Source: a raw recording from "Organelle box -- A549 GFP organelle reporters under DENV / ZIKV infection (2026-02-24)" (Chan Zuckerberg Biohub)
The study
Live A549 human lung adenocarcinoma cells, each well carrying one GFP-tagged organelle marker, were imaged in 3D on a spinning-disk confocal under four conditions: two uninfected replicate wells, Dengue virus and Zika virus. The collection pairs organelle reporters with label-free phase across these conditions; nobody chose this field for what it shows.

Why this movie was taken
It is one uninfected control field, well A5. Left panel: GFP-tagged RAB11A, a marker for recycling endosomes, as the archive's maximum projection, which may not span the cells' whole depth; gamma 0.7, reduced in size, brightest parts can saturate. Right panel: label-free phase of the same field, one plane. Four frames, at 0, 6, 12 and 18 h after the first frame; 0.352 µm per pixel. Filming began a few hours after virus was added to the infected wells; no virus dose is given. Cells can move, divide or detach unseen between frames. Bleaching, drift and focus are uncorrected, and contrast is fixed across movies. Virtual-stain channels are not shown. Fields of one well may overlap and are not independent replicates.

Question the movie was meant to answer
Without infection, how do the RAB11A signal and the cells' appearance, number and position compare across the four time points?

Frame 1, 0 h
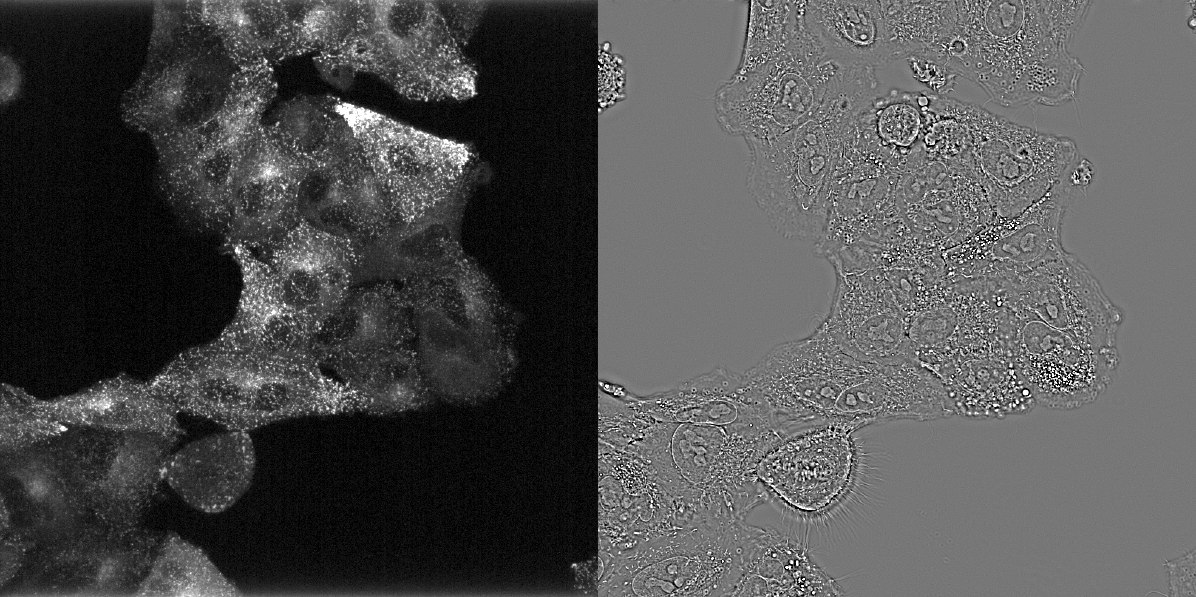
These A549 lung carcinoma cells sort internalised membrane through recycling endosomes marked by RAB11A, a small GTPase. In its GTP-bound form, RAB11A sits on vesicles and recruits FIP adaptors and motors. In other cells these carry receptors, integrins and cadherins from a compartment near the centrosome back to the surface. This uninfected field sets a baseline: how far RAB11A distribution and the cells themselves vary over 18 h without virus.

The cells now form a flat, cohesive but non-confluent island, with free edges where they could spread or migrate. RAB11A marks many fine puncta throughout the cytoplasm, excluded from the dark nuclei, and in several cells a brighter patch beside the nucleus, consistent with the pericentriolar recycling compartment. The diffuse haze is probably cytosolic RAB11A plus unresolved vesicles. Neighbours differ widely in brightness, probably through unequal reporter expression. A few cells concentrate puncta at free corners, most strongly one at the island's upper border, suggesting polarised delivery there, although a single frame cannot show direction of traffic.

At the lower margin, one cell has rounded up on radiating retraction fibres. It has no visible nuclear outline, and a central band of short rods looks like condensed chromosomes, so it is very probably in mitosis rather than detaching. Its juxtanuclear patch is absent and coarse RAB11A puncta lie mainly around its rim. Granule-laden cells and small rounded, blebbing cells, probably dying, show that the culture is already heterogeneous without virus.

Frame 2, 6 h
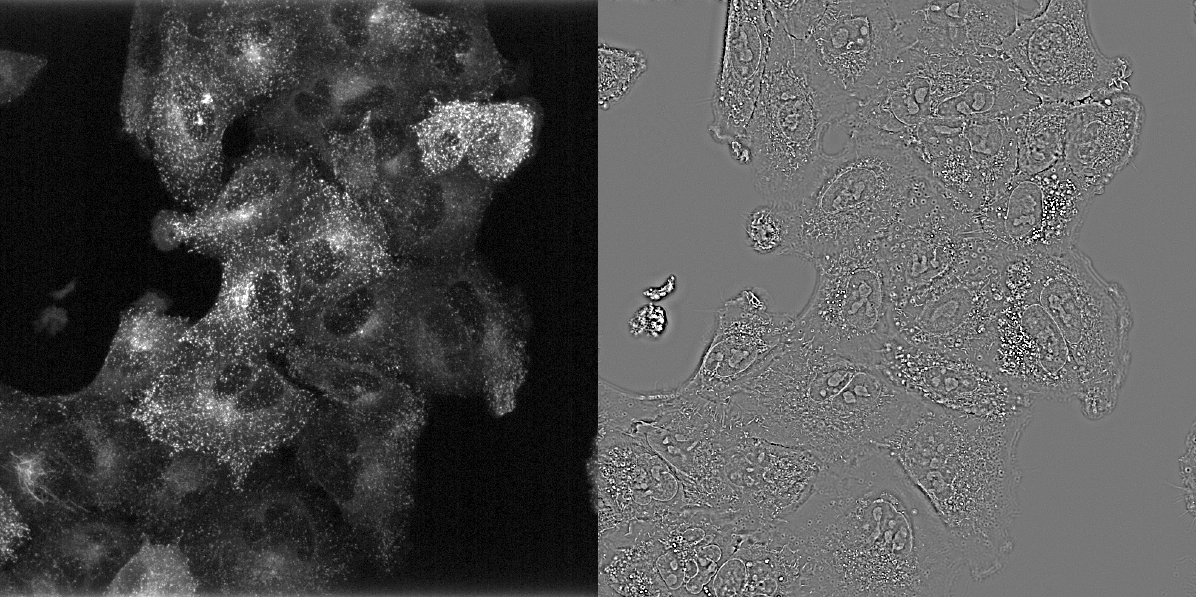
The island has spread and rearranged while keeping its RAB11A pattern: puncta throughout the cytoplasm, often with a juxtanuclear patch. Cells have closed much of the upper cleft, and broad, flat cells now occupy space that was empty beyond the lower margin. Recycling endosomes could supply membrane and integrins for such spreading, but this movie does not test that.

The strongly polarised cell at the upper border is no longer recognisable. Two compact, similarly bright neighbours now sit near its former place, both filled with puncta; they are probably its daughters, with polarity lost or reset at division, though migration could also explain the pair. The rounded cell on retraction fibres has gone, and flat cells lie nearby, which fits mitotic exit and respreading, but detachment remains possible.

In one lower-left cell, RAB11A forms filaments radiating from a focus, probably tubular endosomes along microtubules. Rounded, granular bodies at the left free edge suggest some cell death or shedding without virus.

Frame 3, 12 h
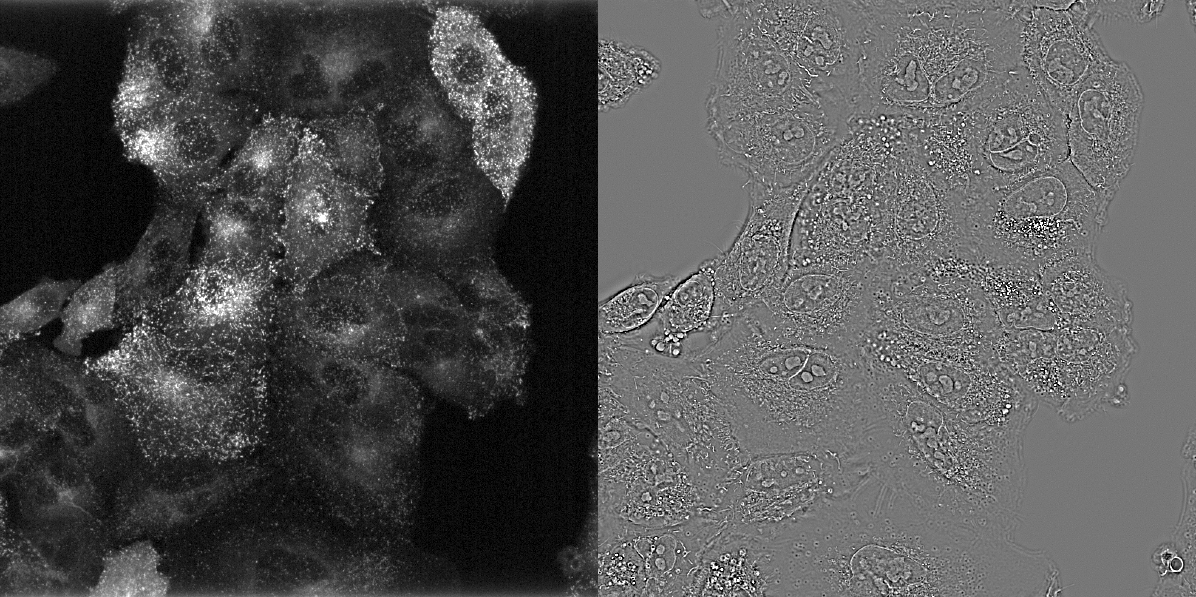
The island keeps remodelling without losing its RAB11A puncta, so both cell position and endosome placement vary widely without virus. The strongly labelled pair has elongated along the upper free edge and kept its matched brightness, which fits sister cells sharing inherited reporter, though it does not prove it.

At the upper-left margin, neighbouring cells now hold dense RAB11A patches between nucleus and free edge. At 6 h, the brightest spots there overlay a nucleus. Probably the centrosome and its recycling compartment have turned outward, as in other migrating cells, but no centrosome is labelled and cell identity is uncertain. In the lower left, RAB11A again forms filaments leaving a focus, fewer and fainter than at 6 h, so this tubule-like form recurs, whether or not in the same cell.

Narrow cells with diffuse, finely punctate RAB11A now bridge the left bay. They may be migrants or daughters of the cell formerly at that edge. The larger rounded bodies there are gone, but a small cluster of blebs remains beneath the narrow cells.

The central-lower cell still shows two abutting nuclei, suggesting stable binucleation rather than a division caught finishing. It is not alone: in the upper centre, two nuclei share one RAB11A patch, and nearby another two are pressed together. Both of these cells carry weak label, so paired nuclei are not confined to strong RAB11A expressors. Granule-laden cells also persist.

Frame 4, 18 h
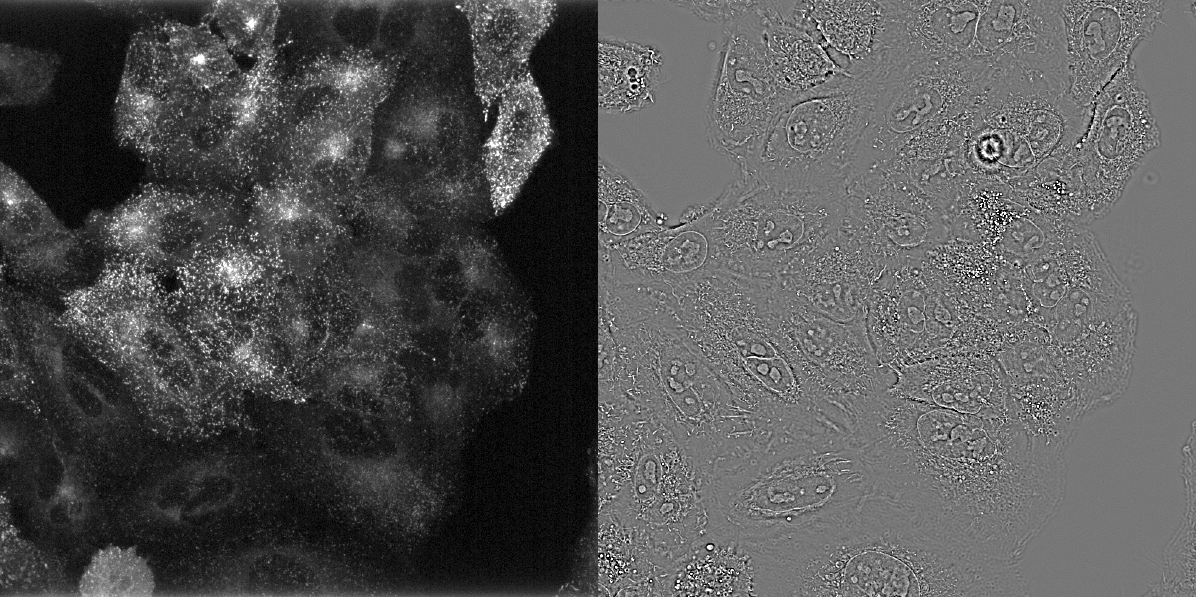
The island keeps exchanging neighbours and filling gaps while retaining its RAB11A puncta and juxtanuclear patches. In the left bay, the narrow cells of 12 h have given way to broader, flatter ones, and the gap beneath them has largely closed, probably by spreading and migration.

RAB11A orientation is not stable: at the upper-left margin one patch now lies inward of its nucleus, so outward turning was transient or these are different cells. A cell bordering the bay does hold its patch toward free space. In the lower left, one faint filament still leaves a RAB11A focus.

The strongly labelled pair remains bright, but its two members, joined along a continuous border at 12 h, are now parted by a cleft over much of that border. This suggests weakened or pulled contacts between probable sisters. At the island's top, two compact, granular cells face each other across a narrow gap, each with one small, intense RAB11A focus. They may be recent daughters regathering recycling endosomes around their centrosomes, though the division was not seen and two retracting neighbours could look alike.

The coarsely vesiculated cell in the upper centre is no longer recognisable; a rounded body in the upper right, about 10 µm across, may be a dying cell or debris. The central-lower abutting nuclei persist, favouring binucleation, and other paired nuclei remain near the top.

Across these samples, cell positions and RAB11A placement vary substantially without virus, with no obvious field-wide loss or collapse of recycling endosomes.

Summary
In other cells, RAB11A-positive endosomes return internalised receptors and adhesion proteins to the surface, often from a compartment near the centrosome. In this island of A549 cells, RAB11A stayed on scattered puncta and juxtanuclear patches from 0 to 18 h while the cells around them rearranged.

At 0 h, one cell concentrated RAB11A toward a free edge, and another, very probably mitotic, was rounded on retraction fibres with a chromosome-like central band. By 6 h, the island had closed most of its upper cleft and occupied space beyond its lower margin. A bright, compact pair lay near the polarised cell's former site, probably as its daughters, and the rounded cell was gone, its fate unseen. At 12 h, the pair had elongated along the edge and narrow cells bridged the left bay. By 18 h, broad cells filled much of that bay, a cleft separated the pair's two members, and two compact cells at the top, each with one RAB11A focus, may have been new daughters. Spreading, migration and division probably all contributed, but none was followed continuously.

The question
This field answers the question partly. All four frames show punctate RAB11A with frequent juxtanuclear patches and large differences between neighbours, without obvious field-wide loss or collapse. Mean signal over the occupied area fell by about 17%, mostly by 6 h. Thin, dim cells entering that area could explain this, and uncorrected bleaching and focus prevent firm comparison of intensity.

Cells remained mostly flat and cohesive, with granule-laden cells throughout and rounded bodies at some times. Occupied area increased at every interval, from about 55% of the field to 70, 76 and 81%, most by 6 h. Two other uninfected fields also filled in. Cell number probably rose, but indistinct borders, paired nuclei and traffic across the field edges leave this uncertain. Positions changed substantially at every interval. One field cannot represent all uninfected cells or show a virus effect.

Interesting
1. RAB11A concentrated toward a free edge at 0 h, but the probable daughters at 6 h were filled with puncta. Together they held about as much signal as the single cell had, within about 10%, as expected if a division shared out the label. Division may reset endosome polarity. Polarisation is clear; lineage is moderately likely. Imaging every few minutes with centrosome and nuclear markers would test this.

2. RAB11A formed radiating filaments in the lower left at 6 h, fewer at 12 h and one faint strand at 18 h; none was evident at 0 h. These could be recycling tubules along microtubules, or vesicles aligned there. Long RAB11A-positive tubules are known in other cells, where the kinesin KIF13A helps form them (PMC9081326). Recurrence is clear; whether one cell is involved, and the filaments' identity, are uncertain. Faster imaging with labelled tubulin, followed by nocodazole, could distinguish them and test microtubule dependence.

3. What appears to be the same cell kept two abutting nuclei from 0 to 18 h, with abundant RAB11A throughout. Cytokinesis may have failed earlier; in other cells RAB11 and its effector FIP3 travel to the furrow and midbody, and a FIP3 that cannot bind RAB11 impairs abscission (PMC3310825). However, at least two weakly labelled cells also show paired nuclei at 12 h, so high reporter expression is not required, and cell fusion is possible. Binucleation is likely; its cause is unknown. Membrane and nuclear labels with lineage tracking, then comparing binucleation across RAB11A expression levels and after depletion, would test this.

